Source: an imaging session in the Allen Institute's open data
# A few tireless cells in a quiet layer: upper visual cortex of an impatient mouse

This mouse had worked with the same eight photographs in 68 earlier sessions, and the upper layer of its primary visual cortex barely stirred when they appeared. Each picture strongly drove one to five of the 340 excitatory neurons in view. Some of those kept answering for minutes on end, and many selective cells fired only after their picture had gone. The tissue as a whole followed the animal, which lunged at the water spout about every three seconds and whose eye drifted one way and snapped back all session. Then a film came on, and within half a minute 136 cells fired bursts.

## The circuit and the experiment

The cells lay 175 micrometres deep, in upper layer 2/3 of primary visual cortex (V1), in a seven-month-old male. Excitatory neurons here receive visual input through layer 4, are held in check by local inhibitory cells, and project to higher visual areas. Their dendrites also collect signals about movement and arousal.

The neurons made the slow calcium indicator GCaMP6s and were imaged 31 times a second at the Allen Institute. Below, a "large transient" is a brightening of at least 20% within half a second, probably a burst of spikes. "Firing" is inferred from rises in fluorescence, including smaller ones. "Neuropil" is the mesh of axons and dendrites between cell bodies. Imaging of this kind often detects fewer than 10% of isolated spikes (Huang et al., 2021, eLife), so a quiet cell is not necessarily a silent one.

For an hour, a picture flashed for 0.25 s every 0.75 s, with grey in between. Licking when the picture changed earned water, licking early postponed the change, and a few flashes were omitted. Five minutes of grey came before and after, followed by ten passes of a 30-second film.

The mouse was impatient, and aborted 1,003 of 1,100 trials by licking early. It did use its eyes: once it had waited three seconds, it licked to 71% of changes and 38% of repeats. But it earned only 87 changes, so the median picture ran for 38 flashes and the longest for 223. That made the session an accidental experiment on prolonged adaptation.

## Familiar pictures drive very few cells hard

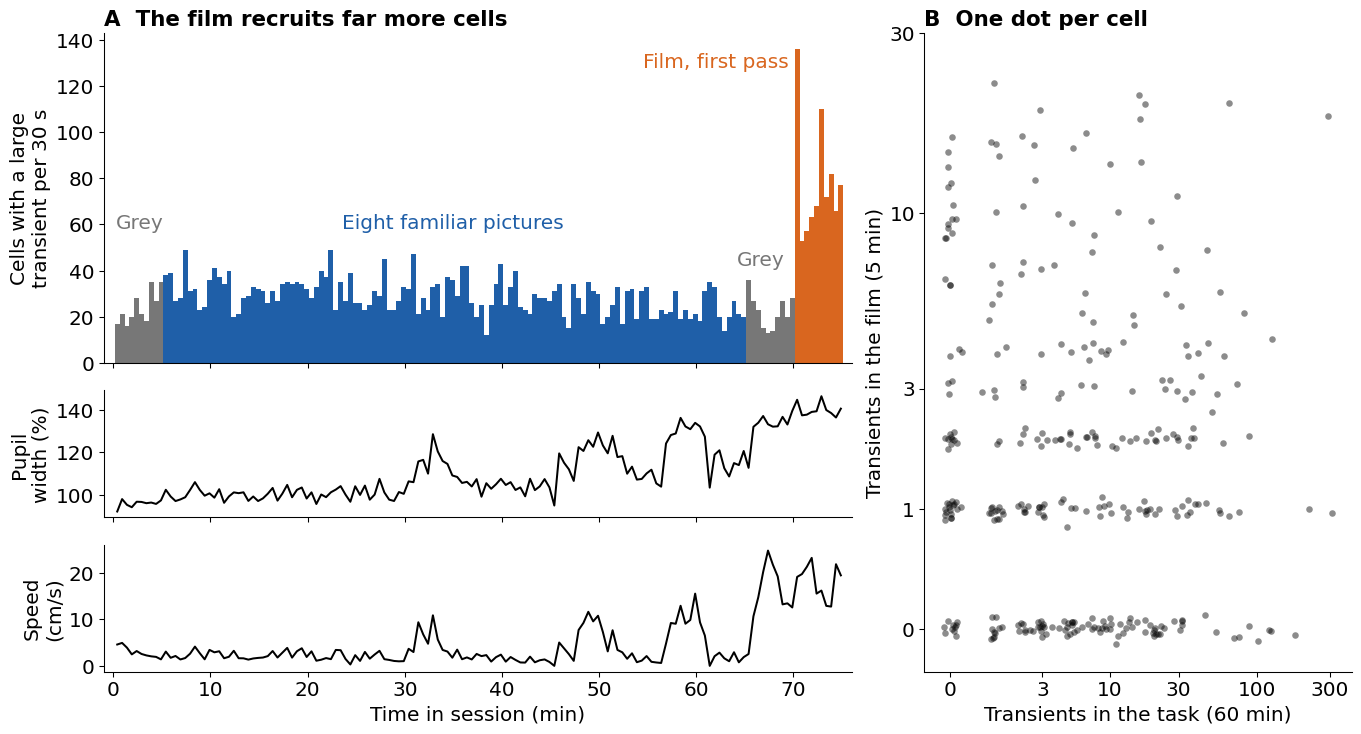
The pictures added little to the layer's output. Cells produced on average 0.27 large transients a minute during the task and 0.23 in front of a grey screen. The median cell produced five in the whole hour, 59 cells produced none, and 29 cells supplied half of the total. Across the session the median transient was a 31% brightening, one in twenty exceeded 100%, and large isolated ones fell to half in about 1.2 s.

About four cells fired detectably in an average flash cycle. In 87 cells (26%) this firing distinguished the pictures better than shuffled picture labels would allow, but the typical one fired on only 5% of the flashes of its favourite. Nine cells fired on more than a quarter. Only 16 cells averaged more than 10% above their grey-screen level for any picture, one to five per picture.

The tissue nevertheless held a clear record of what was on the screen. The cells' fluorescence identified the picture on 95% of flashes in held-out runs, where chance is 12.5%. The neuropil alone gave 96%, and still 91% far from the strong cells. Those cells are therefore the visible tip of a broader pattern, which may consist of incoming axons, dendrites and sparse spikes too small to detect singly.

Other work makes this quietness plausible. In the same task, familiar pictures recruit fewer excitatory cells than new ones, and those cells are more selective (Garrett et al., 2020, eLife). The top of layer 2/3 also has fewer visually responsive cells than deeper levels (O'Herron et al., 2020, eNeuro). The likely mechanism is inhibition strong enough that only the best-matched cells reach bursting. One session cannot say how much of that was learned.

## The film calls on different cells

The quiet cells were capable of much more. In five minutes of film, 239 cells produced a large transient, against 110 to 149 in any of the twelve five-minute stretches of the task. Of the 59 cells with none in the task, 49 produced one during the film, and 16 produced at least five. At least 130 cells fired at repeatable moments of the film.

A cell's activity in the task said nothing about its activity in the film (rank correlation −0.07; panel B above), although it did predict activity on the grey screen (0.52). The busiest tenth of the cells supplied 54% of the transients in the task and 47% on grey. In the film they supplied 10%, exactly their share by head count. Cells are found by their activity, so neurons quiet in both settings are missing. This pushes the correlation down and inflates the share of quiet cells that the film woke.

Arousal alone does not explain the recruitment. During the preceding grey period the mouse already ran almost as fast (15 against 18 cm/s), with a pupil almost as wide, and only 103 cells were active.

The first pass stood out. It recruited 136 cells and the second only 53, at the same running speed. Even 53 was about as many as in the busiest half-minute of the task, which had 49. The sixth pass rebounded to 110, when the pupil was again as wide as on the first and the gaze swung furthest, so the decline was not simple fatigue.

The simplest explanation is that the film contains motion and many more patterns than eight stills, and so meets the requirements of many more narrowly tuned cells. The first-pass surge probably adds unadapted synapses and a brief alerting response. The film was less familiar than the pictures but probably not new, since it closes sessions of this kind and the mouse had already had three.

## Half of the timed cells fire after the picture has gone

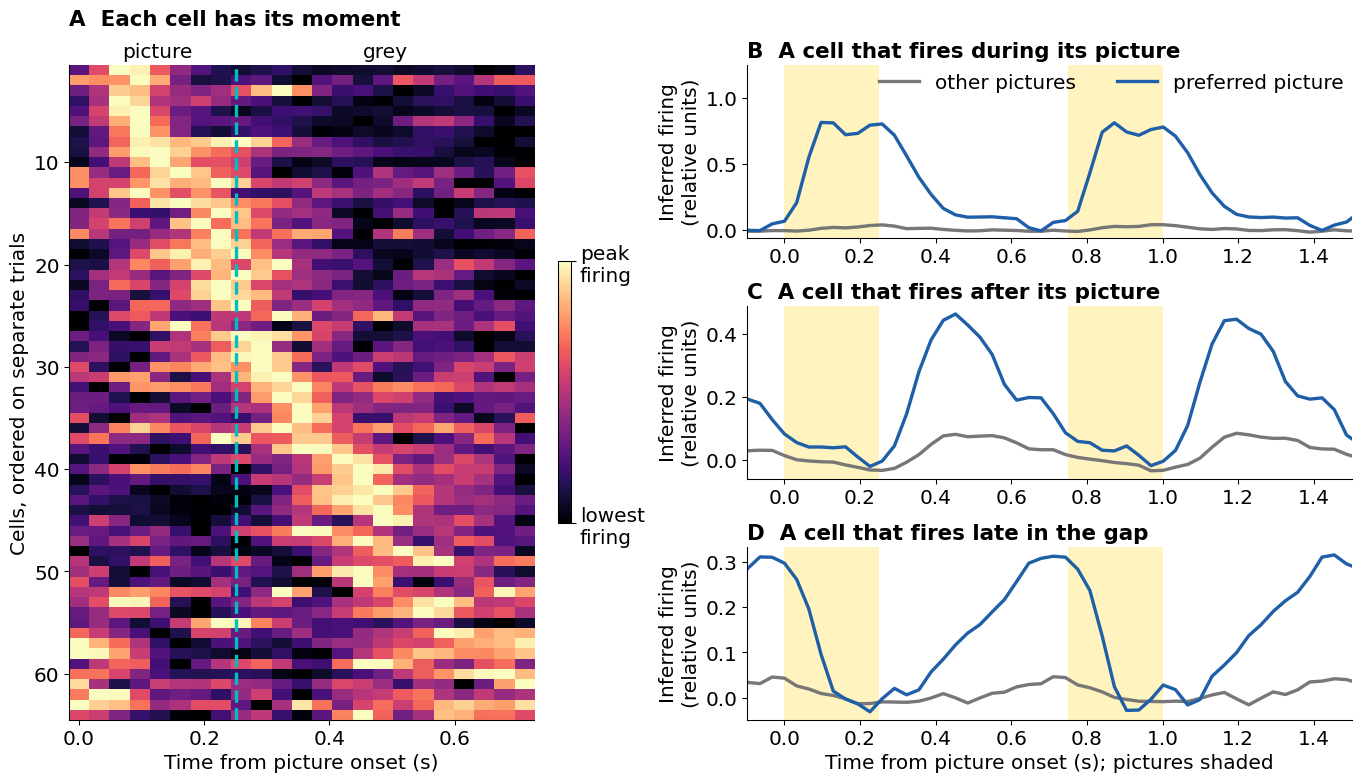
Of the 87 selective cells, 64 fired at a consistent point in the flash cycle. The earliest peaked 65 to 100 ms after picture onset. But 32 peaked in the grey gap, more than 60 ms after the picture had vanished, and 14 of these peaked in the last third of the cycle or just as the next flash began. Together the cells covered the whole cycle.

This was not the lag of a slow indicator, since fluorescence in most of these cells began rising only as the picture ended, or later. Peak times agreed to within 0.1 s between separate sets of runs in 88% of the cells. They also held in 54 of the 64 on flashes with no lick or saccade nearby.

The late firing carried the picture's identity. Detected firing alone, a much thinner signal than total fluorescence, identified the picture on 52% of flashes while it was showing, 42% early in the gap and 33% late in the gap. When a flash was omitted, firing 0.75 to 1.25 s after the last picture had ended still identified it 28% of the time. Shuffled labels rarely reached 20%.

Most of this looks like an after-effect, with little sign of prediction. The 18 cells that peaked early in the gap responded from the very first flash of their picture and stopped as soon as another replaced it. When their picture was omitted, their firing fell by more than 80%. The late cells behaved differently: as a group they kept firing through an omission of their picture, until the next flash cut them off. Offset responses inherited from earlier visual stages could explain the early group, and rebound from picture-specific inhibition could explain either. Such a trace could help bridge the gap that the mouse must compare across, but that is a guess.

Omissions did raise summed firing in the later part of the empty cycle, by 76% over the preceding cycle, yet only two cells showed a reliable increase individually. One of them supplied 54% of the excess. It was suppressed by flashes and was more active still on a long grey screen, so its omission response is best read as release from inhibition. It was also the brightest cell at rest and may not be typical.

## Responses halve at once, then last for minutes

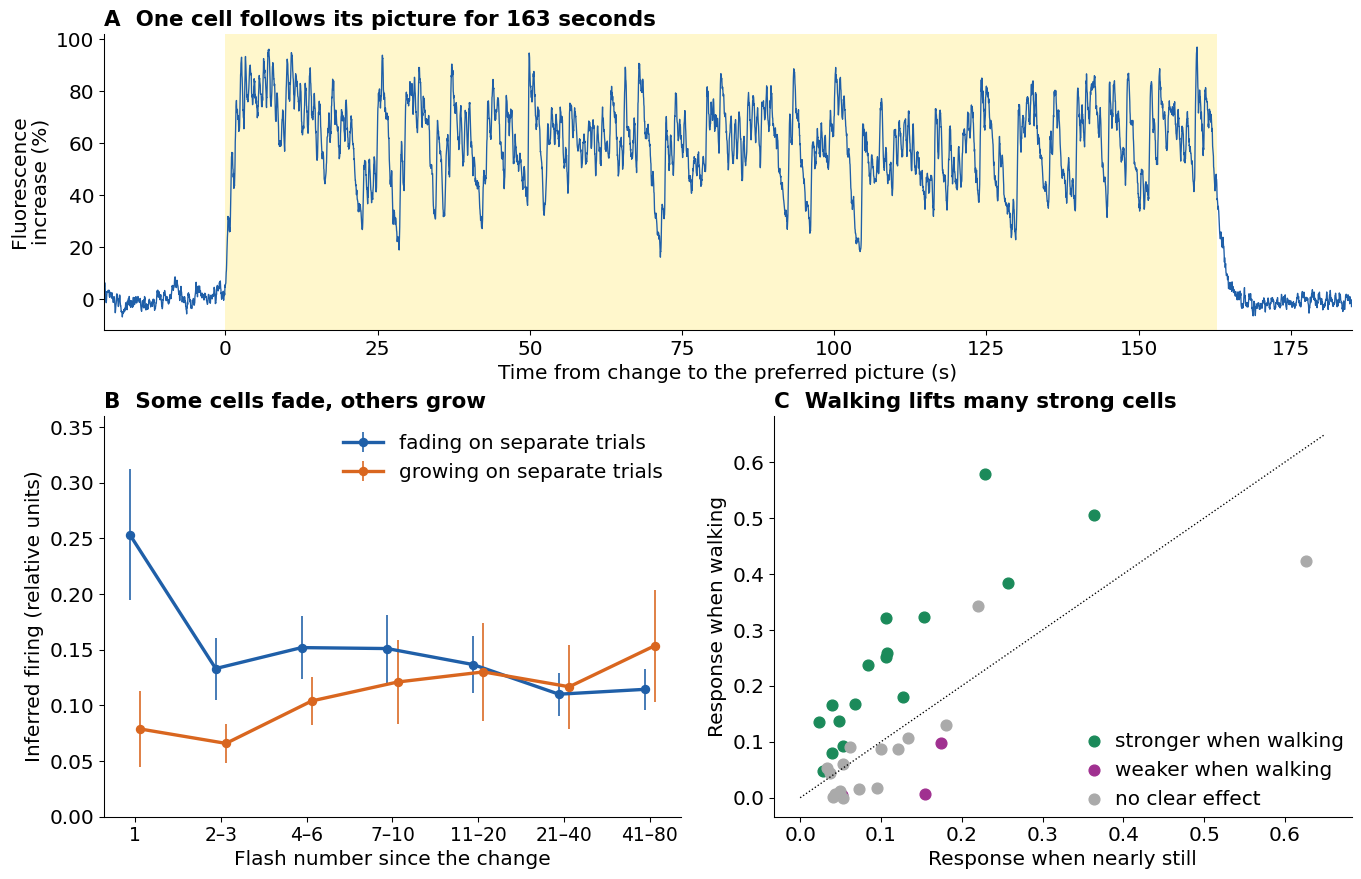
The five strongest cells that fired during a picture adapted in two steps. Their response on flashes two to five was 46 to 49% of that on the first flash, although the exact fraction depends on how the slow indicator is read. Beyond the fortieth flash it was still 29 to 48%. Most of the adaptation thus took under a second, and the following minute added fairly little.

The cell in panel A followed its picture through 215 flashes and 163 seconds, firing on 80% of them. Its fluorescence averaged 65% above baseline over the first fifty cycles and 61% over the last fifty. It returned to rest within seconds of the next change.

Other cells moved in the opposite direction. Among the 35 selective cells with sizeable responses, 15 faded in both of two separate sets of runs and 14 grew in both. Cells classed as growing in one set fired 60% more after the twentieth flash than on the first five in the other set. Cells classed as fading fired 29% less (p = 0.02 for each). The population's summed firing stayed nearly level from about the seventh flash to beyond the eightieth.

The growth is less secure than the fading. It survived allowance for running, pupil size, eye position and time in the session, but the mouse was usually drinking early in a run. In the 27 unrewarded runs the fading held, while the growth was not reliable. Most growing cells fired in the gap, and their weak firing during other pictures grew too, so they may simply have been recovering from suppression during the reward.

Short-term synaptic depression could produce the fast drop, and a balance between depletion and recovery the long plateau. The first flash usually coincided with a lunge, but its response was about as large when the mouse ignored the change. Opposed fading and growth are known in V1 over ten seconds of stimulation, where parvalbumin interneurons promote the fading and a subset of somatostatin interneurons the growth (Heintz et al., 2022, Nature Communications). A similar balance may contribute here, but this session cannot separate it from the aftermath of reward.

## Walking strengthens the few without making the layer busier

The mouse walked faster than 5 cm/s for about a fifth of the task, mostly late in the hour. Walking raised the response to the preferred picture in 16 of the 35 stronger cells, by a median factor of 2.4 among those 16 and about 1.6 across all 35. It clearly lowered the response in three, and several weaker cells also fell almost silent (panel C above). In the strongest picture-driven cells, responses to the other pictures stayed near zero, so walking acted as a gain on an existing preference. Part of this may reflect gaze or slow drift. Within single runs, with eye position and brain motion allowed for, the gain remained clear in three of the five strongest cells.

The layer as a whole did not become busier. Large transients occurred at much the same rate during walking and near stillness, 0.25 and 0.27 per cell per minute. With the mouse nearly still, they fell from 0.29 to 0.23 between the narrowest and widest quarter of pupil sizes.

The hour followed the same trend. From the first ten minutes to the last, the pupil widened by 20% and transients fell by 30%, while overall brightness dropped by less than 2%. Arousal and elapsed time are hard to separate here. The picture code stayed stable, and patterns from the first half of the task identified 92% of flashes in the second.

Locomotion is known to raise visual gain in V1, partly through interneurons that inhibit other interneurons. The results here fit a state in which well-driven cells are amplified while scattered background bursts are not.

## Lunges and saccades move the whole field

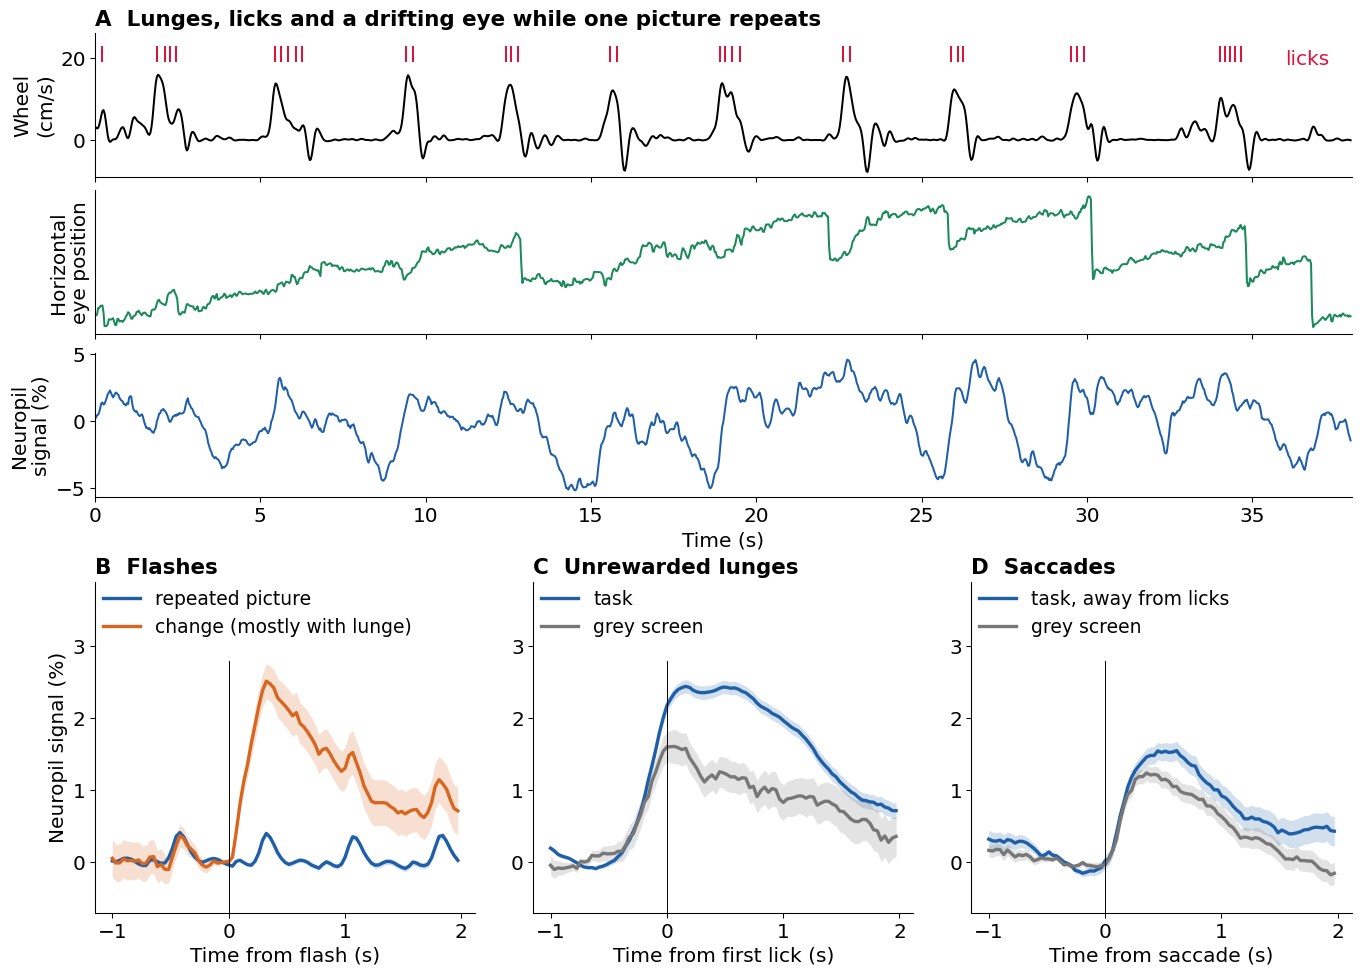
The mouse made 957 bouts of licking during the task, typically 3.3 s apart. A typical unrewarded bout was two licks with a brief push on the wheel, called a lunge here. The habit was already present on the grey screen before the task began.

On average a lunge raised the neuropil signal by about 2.3% and the rate of large transients by half, and 71 cells increased their firing reliably. A repeated picture produced a ripple of only 0.5%, although a slow indicator flattens such a fast rhythm. On held-out stretches, lunges and saccades predicted 23% of the fluctuation in the field's average neuropil signal, with saccades supplying the larger part. Pictures, changes and omissions together predicted 2%. Picture identity lay in the fine spatial pattern, while movement had far more influence on the overall level.

Lunges also shifted the brain, and some of the fastest signal is surely an artefact. However, the neuropil brightened around every cell, and the 2.3% was measured half a second to a second after the lick, when the tissue had largely moved back. Measured sideways displacement of the brain predicted only 5% of the fluctuation. On the grey screen a lunge gave half the neuropil rise and no clear increase in cell firing, so movement may work partly by amplifying visual input.

The eye had an unexpected rhythm of its own. It crept horizontally in one direction and then jumped back, about 14 times a minute during the task. Of 1,051 saccades, 94% went the same way, and the eye drifted the opposite way in 99% of the longer intervals between them. The sawtooth continued on the grey screen, so the pictures did not cause it. The drift persisted with the wheel still but was about twice as fast during walking. It resembles a slow nystagmus, and its cause is unknown.

V1 registered these jumps. Saccades at least a second from any lick raised the neuropil signal by about 1.5% and large transients by about half. The neuropil rise was as large with the wheel still. On the grey screen, where there was little image to displace, it was 1.1%, or 0.7% for saccades on which the mouse did not also speed up. Mouse V1 is known to receive a non-visual saccade signal from the pulvinar nucleus of the thalamus (Miura and Scanziani, 2022, Nature). That input is a likely source, though the screen's edges could contribute.

## Tuned cells register a change even when the mouse ignores it

A changed picture evoked 2.3 times the firing of the preceding repeat within the first third of a second. This total depended heavily on what the mouse did. Among flashes that followed a pause in licking, the population produced about 6 firing events a second for an ignored repeat and 7.5 for an ignored change, which did not differ reliably. It produced 13 for a repeat that drew a lick, and 22 for a change that drew one. So the action alone went with a doubling, and a change added more on top (p = 0.002).

The few cells tuned to the new picture told a different story. Those that fired while it was showing gave about 2.6 times their usual response to a repeat when the mouse ignored the change, and 2.5 times when it licked. The rise in the cells' fluorescence identified the new picture on 17 of the 23 ignored changes. These cells were easily lost in the total, partly because ten of the ignored changes were to one picture that drove this patch only weakly.

What separated detected from ignored changes was diffuse firing among the other cells, some of which may be neuropil signal mixed into theirs. The difference in total firing was present within 160 ms, well before the typical lick at 450 ms. It remained after leaving out the fifth of detected changes on which the brain had already begun to shift. That does not make it a perceptual signal, because diffuse firing also preceded licks to unchanged pictures.

The tuned cells probably respond strongly to a change because their inputs are not yet adapted, whatever the animal does next. The diffuse firing may help trigger the lunge, or may reflect a lunge already in preparation, and the recording cannot choose between these. My guess is that most missed changes were seen by V1 and not acted on.

## What this session adds

In one plane of one mouse, long-familiar pictures were carried by a handful of strong, durable cells on top of a faint but informative background. Their firing was spread across both the picture and the gap. Walking strengthened many of them, and they marked a change whether or not the mouse answered it. Many of their neighbours were quiet for these eight pictures and ready to fire for something else. No inhibitory cells or inputs were recorded separately, so the mechanisms offered here are inferences from other work.

